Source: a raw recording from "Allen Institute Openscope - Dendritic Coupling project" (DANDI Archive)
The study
Awake, head-fixed mice, free to run on a wheel, watch a screen while a dual-beam two-photon mesoscope records two depths of a visual area at once. It asks whether coupling between apical dendrites and somata depends on how well visual input matches predictions. Mice were habituated to Gabor sequences and natural movies, whose patterns were violated in later sessions.

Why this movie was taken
It is one excerpt of many, not chosen for its content, from a session with reversed movie playback. Female mouse 662470 (Rbp4-Cre;Camk2a-tTA;Ai93, 93 days), lateromedial visual area; GCaMP6f in layer 5 pyramidal neurons brightens as calcium rises. Left: nominal 12 µm, aimed at apical dendrites. Right: nominal 344 µm, aimed at cell bodies. Contrast is fixed but separate per panel; bright cells can ghost in the other panel. Motion-corrected and denoised; 9.5 Hz, three raw frames averaged per frame (about 0.32 s); 0 to 50.18 s; scale not recorded. Movies: 'flower' reversed 0.8-9.8 s, reversed then forward 10.8-19.8 s; 'Touch of Evil' reversed 20.8-29.8 s, forward then reversed 30.8-39.8 s; 'flower' forward then reversed 40.8-49.8 s; blank between. Mean running speed per 2.5 s: 0-7 cm/s.

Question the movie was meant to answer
How does calcium in each plane behave over time, and does it relate to the movies, playback direction or running?

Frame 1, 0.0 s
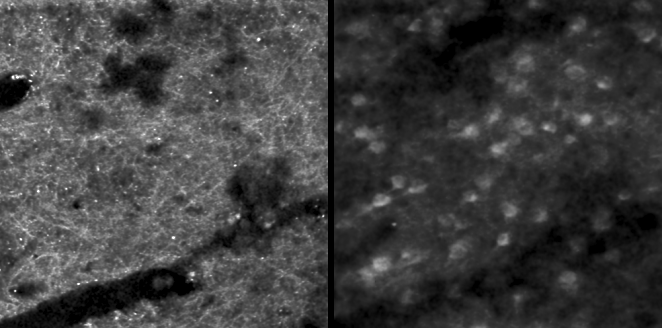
Layer 5 pyramidal neurons are being sampled at two ends. Their somata lie in the deep plane, and each normally sends an apical dendrite up to branch as a tuft near the pial surface. In such neurons, basal and perisomatic inputs largely drive spiking, while the tuft receives much long-range feedback. Backpropagating spikes and dendritic calcium spikes can link the two compartments, opening voltage-gated calcium channels whose calcium influx GCaMP6f reports over hundreds of milliseconds. The experiment asks whether reversing familiar movies, and so violating learned temporal order, changes activity at either end or their coupling.

The superficial plane shows a dense felt of thin processes and bright puncta, consistent with tuft branches cut in cross-section or running in plane, interrupted by unlabelled vessels or their shadows. The deep plane holds a few dozen scattered somata, several with dim centres, as expected when GCaMP6f is largely excluded from the nucleus; a few show stubs of proximal dendrite.

The animal is viewing a blank screen, 0.8 s before the first reversed clip. Somata differ moderately in brightness, but one frame cannot separate calcium from expression level or focal position, so this serves only as a provisional baseline. Nor can any tuft branch be assigned to a particular soma.

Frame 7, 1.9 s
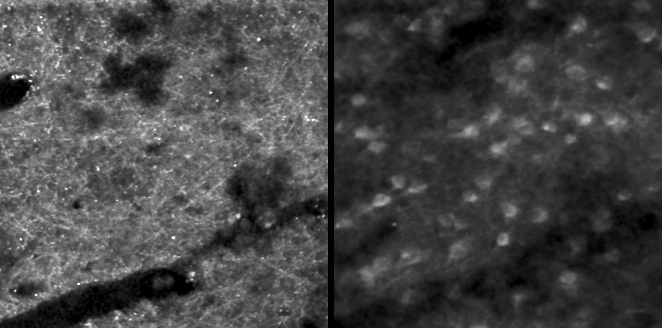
Layer 5 neurons are firing sparsely and individually rather than as a population, as brief calcium transients in a few cells while most somata hold steady. One soma at the lower left of the deep plane was already raised at 0.0 s, peaked at 0.3 s and had nearly faded by 0.6 s. Its early brightness was therefore largely calcium, and since it came before the clip, the activity was probably spontaneous. A soma near the right edge, already rising at 0.9 s, just after clip onset, flashed at 1.3 s and was falling at 1.6 s; another on that side is brighter at 1.9 s.

In the superficial plane, a long oblique process ending just above the branching vessel brightened at 0.9 s, peaked at 1.3 s and then declined, while separate clusters of puncta and a right-edge stretch are brighter at 1.9 s. These suggest branch-sized calcium entry, from either backpropagating spikes or local dendritic events. The oblique process rises and falls in step with the flashing soma, but one shared transient cannot show that they belong to one cell, because no continuity is visible, and one onset cannot establish a visual response.

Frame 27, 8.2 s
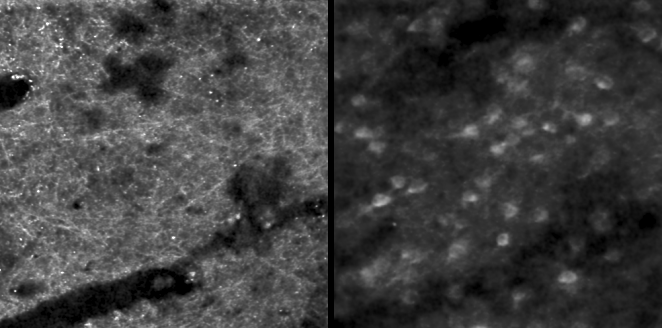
Layer 5 activity passes from one neuron to another while the reversed flower clip plays, apart from one brief shared event. At 2.2 to 2.5 s three somata on the right of the deep plane flare together, and a long beaded process with a side branch at the right of the tuft plane, faint at 1.9 s, lights in step and is nearly gone by 2.8 s. One of these cells may own it, or all may share input. At 3.2 s a neighbouring right-hand soma fires strongly and is largely down by 3.8 s, with no branches lit beyond that fading process, so a burst can leave the imaged tuft plane quiet.

Single turns follow: a lower-left soma at 2.8 to 3.2 s, an upper-left soma peaking at 4.7 s as a left-hand process lights, then two others, one left and one central, at 6.0 s. A lower-right soma is just starting to rise now. Decline within about a second fits calcium clearance after short bursts, while most neighbours stay steady, arguing against a strong shared drive. Selectivity for different moments in the clip could produce this staggering, but so could spontaneous firing.

Two compact left-hand groups of tuft processes light from 3.8 s, peak at 4.1 s and are quiet by 5.0 s. A small bright spot in the central deep plane follows the same course and could be a dendrite of their parent. Another cluster, at upper left, is bright now. Calcium entry is thus mostly confined to small branch groups.

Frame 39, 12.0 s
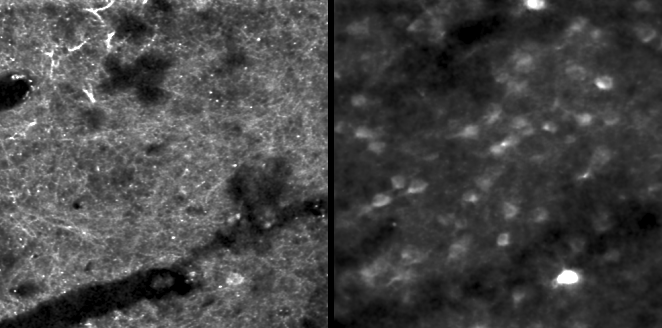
At least one layer 5 neuron has now probably produced a large, multi-branch dendritic calcium event, the strongest activity in the tuft plane so far. Several separated stretches of process at upper left, including a forked one, light up together at 12.0 s, having been quiet at 11.4 s and only faintly raised at 11.7 s. This synchrony suggests a shared trigger within one tuft, such as a dendritic calcium spike or a burst of backpropagating spikes, though several cells could contribute. A soma at the upper edge of the deep plane follows the same steps, slightly raised at 11.7 s and intense at 12.0 s, so it is the better candidate owner. The lower-right soma was already near its maximum at 11.7 s, before the branches were strong. The round patch below the large superficial vessel matches its position, so it is probably a ghost.

Firing also shows a small recurring group. When the lower-right soma flared at 8.5 to 8.8 s, two lower-edge somata and a thin process on the right of the deep plane were raised by 9.2 s, and a central soma peaked at 10.1 s, in the blank. At 11.7 to 12.0 s the lower-right soma, one of the lower-edge somata, the central soma and the thin process rise together again. This hints at shared input to a few cells.

The joint event comes about 1.2 s into the second clip, but a single occurrence cannot tie it to the stimulus.

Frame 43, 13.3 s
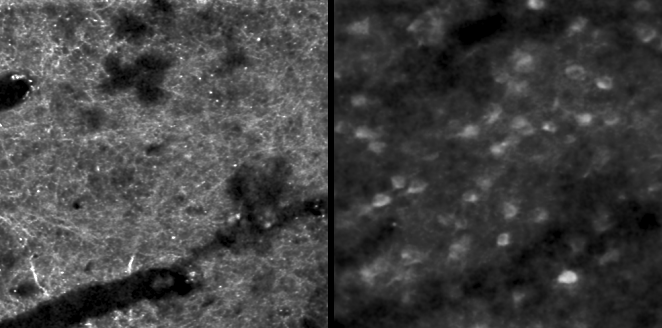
The multi-branch tuft event is ending as a unit, while calcium rises in a different set of branches. The upper-left processes stay bright at 12.3 s, fade together by 12.6 s and are near background by 13.3 s. The upper-edge soma, which rose with them, peaks at 12.3 s and falls more slowly, remaining raised at 13.3 s. This shared course supports one cell and one trigger, though it does not separate a dendritic calcium spike from backpropagating spikes. Two separated processes above the large vessel, at lower left, appear together at 12.9 s and are brighter at 13.3 s, possibly branches of another tuft.

The lower-right soma also falls steadily but remains raised. Thin dendrites often clear calcium faster than somata because of their high surface-to-volume ratio; in V1 layer 5 cells, somatic transients rise and decay more slowly than dendritic ones [PMC6974354]. Its superficial patch fades with it, which fits a ghost.

Other somata take brief turns: one at upper right peaks at 12.3 s, one at upper left at 12.6 s. Neither onset coincides with that of the new branches, and the staggering still argues against a strong shared response to the clip.

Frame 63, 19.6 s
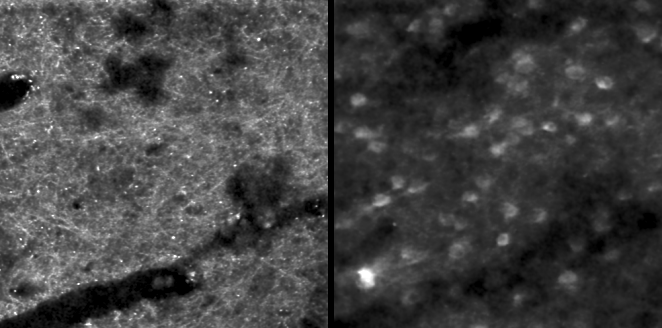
Layer 5 firing keeps passing between individual neurons, and one pair of tuft branches now gives evidence of a shared trigger. The two lower-left processes lit at 13.3 s are dark by 14.2 s, then brighten again together, more weakly, at 15.5 to 15.8 s before fading by 16.4 s. Such repeated co-activation suggests branches of one tuft, though two co-driven cells remain possible.

An upper-right soma also flares at 15.5 s, peaks at 15.8 s, stays raised at 16.4 s and has largely recovered by 17.4 s. At its peak a short stretch of process below it and a smaller cell body beyond light up too, which could be its own dendrite and a co-active neighbour. It was quiet at 13.3 s, when the lower-left branches were brighter, so it is a weak candidate for their parent. If the clip reverses direction halfway, near 15.3 s, the flare falls close to that switch, but one event cannot establish a response.

At 18.3 to 18.6 s several distant somata, mostly on the left, are raised in overlapping turns. A lower-left soma then fires from 18.9 s, becomes intense at 19.3 s and is still bright at 19.6 s, probably from a strong spike burst. No multi-branch tuft event accompanies it, but its tuft may lie outside the imaged plane.

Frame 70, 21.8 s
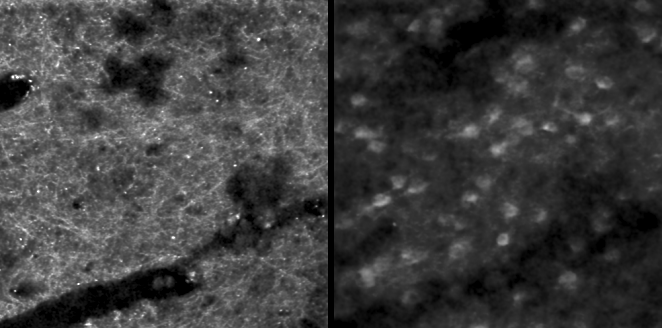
The tuft plane has just produced its most widespread calcium event so far, and it sweeps through territories one after another rather than igniting at once. Stretches at upper right, faint at 20.2 s, peak at 20.5 s; lower-left ones, faint at 20.5 s, peak at 20.8 s together with a long process beside the branching vessel; upper-left ones are brightest at 20.8 to 21.1 s, and all are near background by 21.5 s. This staggered order suggests several tufts or local events rather than one dendritic spike.

The lower-left soma was recovering from its first burst by 20.2 s, then clearly fires again at 20.5 s, as the upper-right stretches peak and the lower-left ones begin, before clearing to near baseline by 21.8 s. It could therefore own some of these branches. However, its stronger first burst lit none of them, so coincidence with other active cells remains possible.

The upper-right activity had already begun before the reversed 'Touch of Evil' clip started at 20.8 s, so clip onset cannot have evoked the event as a whole. The later territories could still be onset-related, but a single occurrence cannot show it.

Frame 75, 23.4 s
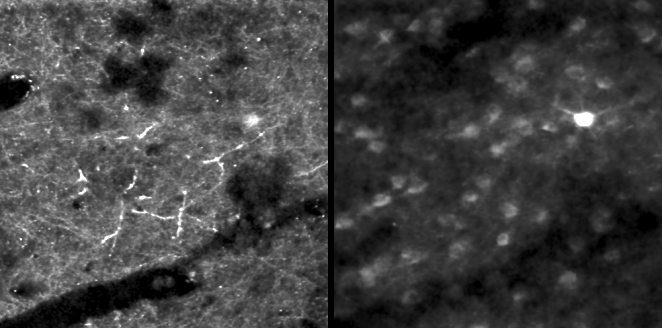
One layer 5 neuron has probably fired an intense spike burst, in the widest paired soma and tuft event so far. A right-hand soma, steady through 22.7 s, rises modestly at 23.0 s and by 23.4 s is intensely bright, with calcium also raised in its proximal dendrites. Many separated stretches across the middle of the tuft plane, some forked, brighten faintly at 23.0 s and strongly at 23.4 s.

Their matched rise fits one tuft engaged by backpropagating spikes, a dendritic calcium spike, or both reinforcing each other, as known in layer 5 cells. The same soma fired more weakly at 3.2 s without these branches, which would fit a tuft that needs a strong or fast burst; in slices, distal dendrites of V1 layer 5 cells gave reliable calcium signals only when somatically driven spiking exceeded about 50 Hz [PMC6974354]. Sampling at 0.32 s cannot show which end led, and no visible trunk links them, so co-active neighbours remain possible. The round superficial patch matches the soma's position and is probably its ghost.

A right-edge process is separate: it is already lit at 22.7 s, peaks at 23.0 s and is fading, as is a left-edge soma. The burst comes about 2.6 s into the reversed clip, too isolated to attribute to it.

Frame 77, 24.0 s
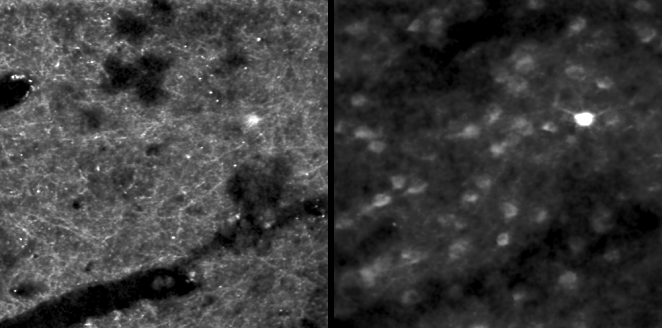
The candidate tuft is clearing its calcium as a unit, while the matching soma lags behind it. All the separated branches lit at 23.4 s, forked ones included, dim together by 23.7 s and are close to background at 24.0 s. Rising and falling in step strengthens the case for one shared trigger, most simply within a single tuft, although tightly co-active cells would look similar.

The right-hand soma remains intensely bright at 24.0 s, and its proximal dendrites, though dimmer, are still visible. The soma is saturated at this contrast, but its superficial ghost is not: that patch is brightest at 23.7 s and has lost about a third of its rise by 24.0 s. Somatic calcium therefore probably peaked a fraction of a second after the branches and is already falling. Thin branches probably clear faster because of their high surface-to-volume ratio, though a few spikes that no longer engage the tuft could also prolong the somatic signal. The patch outlasting the branches supports the ghost reading.

Most other somata hold steady, so the reversed clip is not driving a broad response here.

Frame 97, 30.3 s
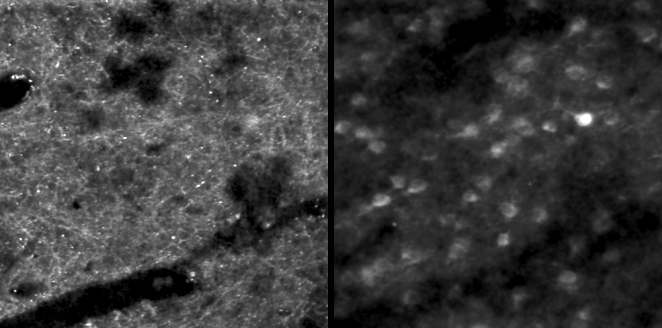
The right-hand layer 5 neuron cleared its calcium and then fired again, this time without its candidate tuft. Its soma is smaller and dimmer at 24.9 s, much reduced by 26.2 s and lowest around 28.1 s, which fits calcium extrusion and buffering after the burst more simply than prolonged spiking. At 29.4 s it is intensely bright again, with a proximal dendrite raised, and it peaks at about 29.7 s and is declining at 30.3 s.

The middle branches lit at 23.4 s stay dark throughout this second burst, at no more than a tenth of their earlier rise, although the ghost of the soma reaches about two thirds of its earlier peak. The cell can therefore load its soma heavily without visibly engaging these branches, unless they belong to another cell. Lower spike frequency, inhibition of the tuft or missing apical input could each explain it. The superficial round patch fades and returns with the soma, strengthening the ghost reading.

A different set of branches does light at 29.7 to 30.0 s: two parallel stretches at right, a short one at upper left and others near the branching vessel. They were dark in the 23.4 s event, so another cell probably owns them; an upper-right soma that rises at 29.4 to 29.7 s is one candidate. A central soma also flares at 24.9 s and is down by 26.2 s. The second burst precedes the clip's end at 29.8 s, so the return to blank did not trigger it.

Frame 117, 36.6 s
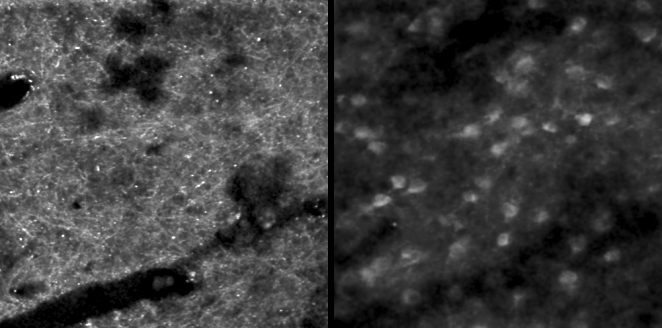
Layer 5 firing becomes briefly more shared: three separated somata in the central and upper-central deep plane are raised together at 34.4 s and lower by 35.7 s. Their peaks are staggered, at 34.1, 34.4 and 35.0 s. This could reflect common input during the forward part of 'Touch of Evil' or chance overlap, since most neighbours stay steady. As the first peaks, a few puncta almost directly above it light faintly, possibly its apical processes. Single-cell turns precede it. A left-central soma, barely visible at 30.3 s, flares at 31.2 to 31.6 s just after clip onset and fades by 33.5 s; another on the left is intense at 33.5 s and largely down by 34.4 s.

The right-hand neuron fires two further modest bursts, rising again at 31.2 s and at 33.1 s from a dip at 32.8 s, and is much reduced by 35.7 s. Neither burst raises its candidate tuft: the middle branches stay flat throughout. Both loaded the soma less than the 29.7 s burst, so weaker bursts probably fail to reach or ignite the tuft. Only small local brightenings appear, such as beside the lower-left vessel at 31.2 s and at upper left at 32.2 s.

If playback reverses midway, near 35.3 s, the quiet somata at 35.7 s argue against a strong population response to the switch.

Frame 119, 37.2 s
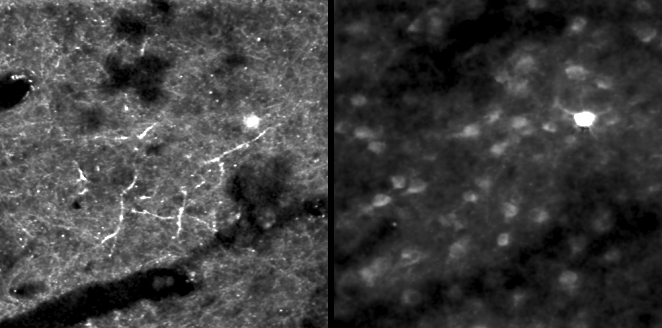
The right-hand layer 5 neuron has probably burst strongly again, this time with calcium rising across a wide tuft territory. Its soma, only moderately bright at 36.6 s, is intense by 36.9 s and brighter still at 37.2 s, with raised calcium in its proximal dendrites. Separated and forked branches across the middle of the superficial plane, quiet at 36.6 s, appear together at 36.9 s and strengthen in step with the soma.

This repeats the pairing at 23.0-23.4 s, making chance overlap less likely and weakening the suggestion that the branches belong to another cell. Backpropagating spikes, a dendritic calcium spike, or both could be responsible; both ends rise within the same 0.32 s step, so the leader is unknown. If the branches are its tuft, the unmatched bursts show variable engagement. Burst size alone hardly explains it, because the ghost of the soma rose almost as much at 29.7 s, when these branches stayed dark; spike frequency, tuft inhibition or apical input could set the difference.

Most neighbours stay steady. The burst comes about 1.6 s after the presumed switch to reversed playback, but this cell's earlier bursts had no such switch, so attribution remains weak.

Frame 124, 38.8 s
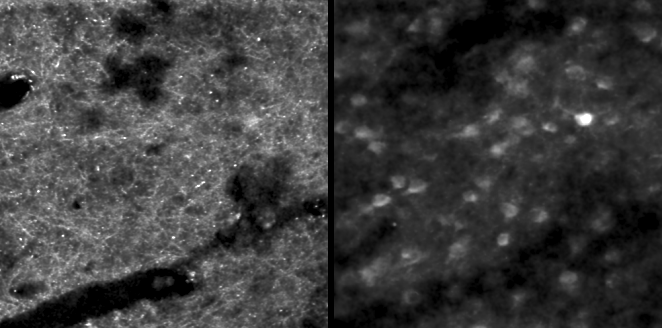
The candidate tuft again clears calcium as a unit, repeating the course of the earlier paired event. All the separated branches are much dimmer by 37.6 s and only faint traces remain at 37.9 s, with no second rise through 38.8 s. Two events with the same branch set, joint onset and joint decay strongly favour one tuft with one brief trigger, though the movie cannot show whether backpropagating spikes or a dendritic calcium spike supplied it. One short oblique stretch stays lit throughout, so it probably belongs to another cell.

The right-hand soma is smaller and less intense but still bright at 38.8 s. Its superficial ghost, which is not saturated, shows somatic calcium falling from 37.6 s onward, but more slowly than after the first paired event: about half of the rise remains at 37.9 s, where only a quarter remained at the same delay before. Its proximal dendrites also brighten slightly at 38.2 s before dimming. Some further spiking that does not engage the tuft therefore probably follows the burst, although a larger calcium load could slow clearance too.

Neighbours mostly hold steady while the clip continues.

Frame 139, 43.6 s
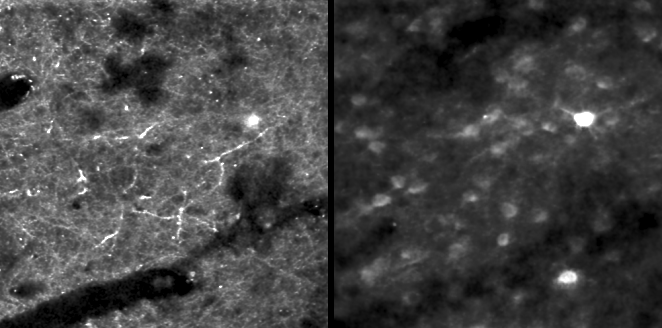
The right-hand layer 5 neuron has probably burst again, with calcium filling both its soma and its candidate tuft for the third time. First its soma brightens modestly at 39.4 to 39.8 s, so extra spikes probably added to the earlier burst, with no change in the branches. It then decays to a low level by 41.3 to 42.9 s. It is rising at 43.2 s, and by 43.6 s the soma and proximal dendrites are intense, while separated, forked branches absent at 42.9 s span the middle tuft plane. Repeated pairing strengthens their assignment to one cell, and the small unmatched rise fits weaker spiking that does not engage the tuft.

The lower-right soma also becomes intense. Branches nearer the left edge light as well, but these are probably neither cell's: the same group lit at 4.1 s, when both somata were quiet, together with a small bright spot in the central deep plane that is raised again now. A third cell is therefore probably active at the same moment. Elsewhere, an upper-left soma flares at 39.4 to 39.8 s and one at the lower edge at 40.4 s.

The joint event comes about 2.8 s into 'flower', presumably during forward playback, so reversal is not required for it.

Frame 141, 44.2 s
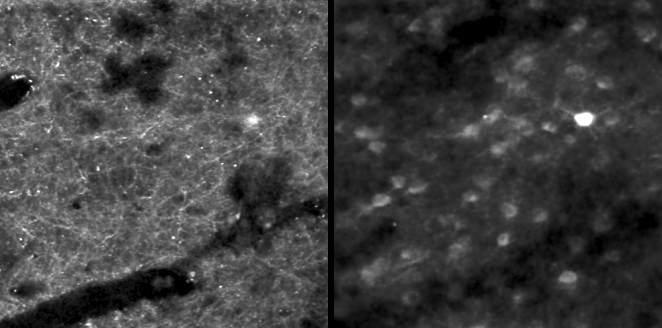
The candidate tuft clears its calcium as a unit for the third time. Its forked branches through the middle of the superficial plane dim together at 43.9 s and leave only faint traces at 44.2 s. This roughly 0.6 s course matches the two earlier paired events, so each probably reflects a brief dendritic trigger rather than sustained tuft depolarisation. The left-edge branches fade on the same schedule, but their earlier independent lighting still points to a third cell, whose probable dendrite in the deep plane fades more slowly.

The two somata recover differently. The lower-right one is clearly dimmer at each step, with its darker centre visible again, which suggests a smaller burst now being cleared. The right-hand soma stays saturated, but its probable superficial ghost peaks at 43.9 s and has weakened by 44.2 s, and its proximal dendrites have lost about two thirds of their rise by then, so somatic calcium is probably already falling beneath the clipped signal.

Most other somata hold steady during the presumed forward playback, arguing against a broad response.

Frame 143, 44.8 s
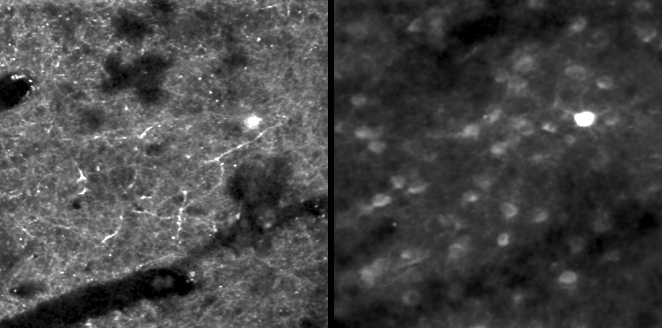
The right-hand layer 5 neuron has probably fired a second burst before clearing the first, re-engaging its candidate tuft about 0.9 s after the previous event. The forked and beaded branches across the middle superficial plane, only faint at 44.2 s, brighten together at 44.5 s and remain lit at 44.8 s. This repeat favours discrete triggers in quick succession over one long tuft depolarisation.

The clipped soma cannot show a fresh rise clearly, but its probable superficial ghost, falling until 44.2 s, turns and is brighter by 44.8 s, and its proximal dendrites brighten again at 44.5 and 44.8 s, recovering most of the level they had at 43.9 s. Renewed spiking therefore accompanies the tuft event, as in the earlier pairings, rather than the tuft acting alone.

The lower-right soma shows no second rise, and the short forked branch left of centre relights, as it also did with the right-hand cell at 23.4 s and 37.2 s. That branch therefore probably belongs to the right-hand cell, while processes nearer the left edge relight little, which fits their separate ownership.

Other somata stay steady during presumed forward playback, so bursting seems cell-specific.

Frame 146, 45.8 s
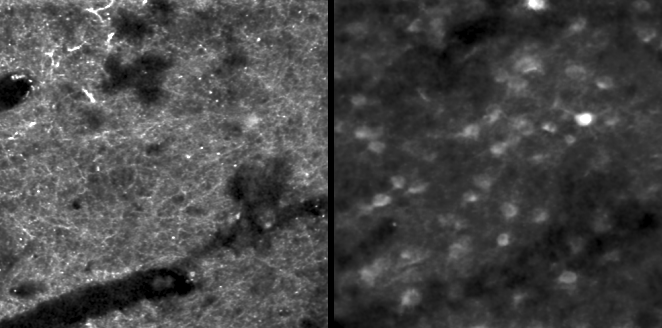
A second layer 5 neuron has probably just burst and engaged its own tuft as the right-hand cell recovers. Several separated and forked upper-left branches, faintly raised at 45.4 s, are intense together at 45.8 s, when a soma at the deep plane's upper edge flares. This repeats the pairing of 12.0 s, with the same branches and the same soma, which makes chance overlap less likely. The faint rise at 45.4 s appears at both ends, in the branches and slightly in the soma, so coarse sampling cannot establish which led; the soma is also partly cropped. A lower-edge soma brightens too, but it was quiet at 12.0 s, so it is a poor candidate owner.

The right-hand tuft faded together by 45.1 s and was near background by 45.4 s, while its soma and probable ghost shrink, fitting clearance. A thin streak newly visible in the deep plane matches a lit superficial branch, so it is probably a ghost.

This comes near the presumed midway reversal (45.3 s), but the 12.0 s event had no such switch, so a link is unproven.

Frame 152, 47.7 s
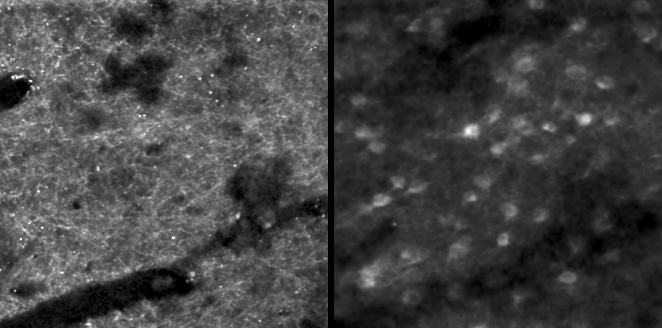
The second layer 5 tuft has cleared its calcium, and firing has passed to another neuron. The upper-left branches are still lit at 46.1 s but mostly gone together by 46.4 s, the same brief joint course seen at 12.0 s. The upper-edge soma fades more slowly, still a little above baseline at 47.3 s, which fits slower clearance in a larger compartment. The lower-edge soma also dims by 46.4 s, but its silence at 12.0 s still makes it an unlikely owner. The deep streak vanishes with the branches, supporting the ghost reading.

A central soma, quiet through 46.7 s, rises at 47.0 s, peaks at 47.3 s and is falling at 47.7 s, as after a short burst. Only a few puncta almost directly above it light up on the same schedule, as they did more faintly with this soma's transient at 34.1 s, so they are probably its own apical processes in cross-section; no broad tuft event follows. This suggests limited tuft engagement, or a tuft mostly outside the plane.

A lower-left soma also rises from 47.0 s and is brightest at 47.7 s, while the right-hand soma keeps clearing. Most neighbours hold steady during presumed reversed playback.

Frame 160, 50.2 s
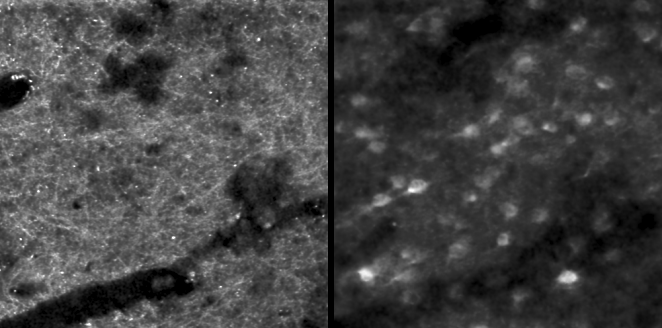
The lower-right layer 5 neuron has probably fired a strong burst, as part of a small group that has now been active together three times. Its soma is dim at 48.0 s, saturated from 48.6 to 49.2 s and declining by 49.9 s. Two lower-left somata, a lower-edge soma, a central one and a thin deep process at right, probably a proximal dendrite, rise with it. Four of these, with the lower-right cell among them, were also active around 8.5-10.1 s and 11.7-12.3 s. Shared input to a few cells, or connections among them, would explain this better than independent firing; both are guesses. The lower-right soma burst without the others at 43.6 s, so the grouping is not fixed.

A smaller tuft event accompanies it. Separated stretches at upper right and beside the branching vessel brighten at 48.9 to 49.2 s and are gone by 49.9 s. Any member of the group could own them, so ownership stays open. The streak below the large vessel sits at the lower-right soma's position, so it is at least partly a ghost.

At 50.2 s a left-central soma flares and a lower-left one rises again, about 0.4 s after clip end. One pairing cannot establish an offset response. Over the movie, sparse cell-specific bursting, sometimes paired with tuft calcium, is clearer than any link to stimulus or running.

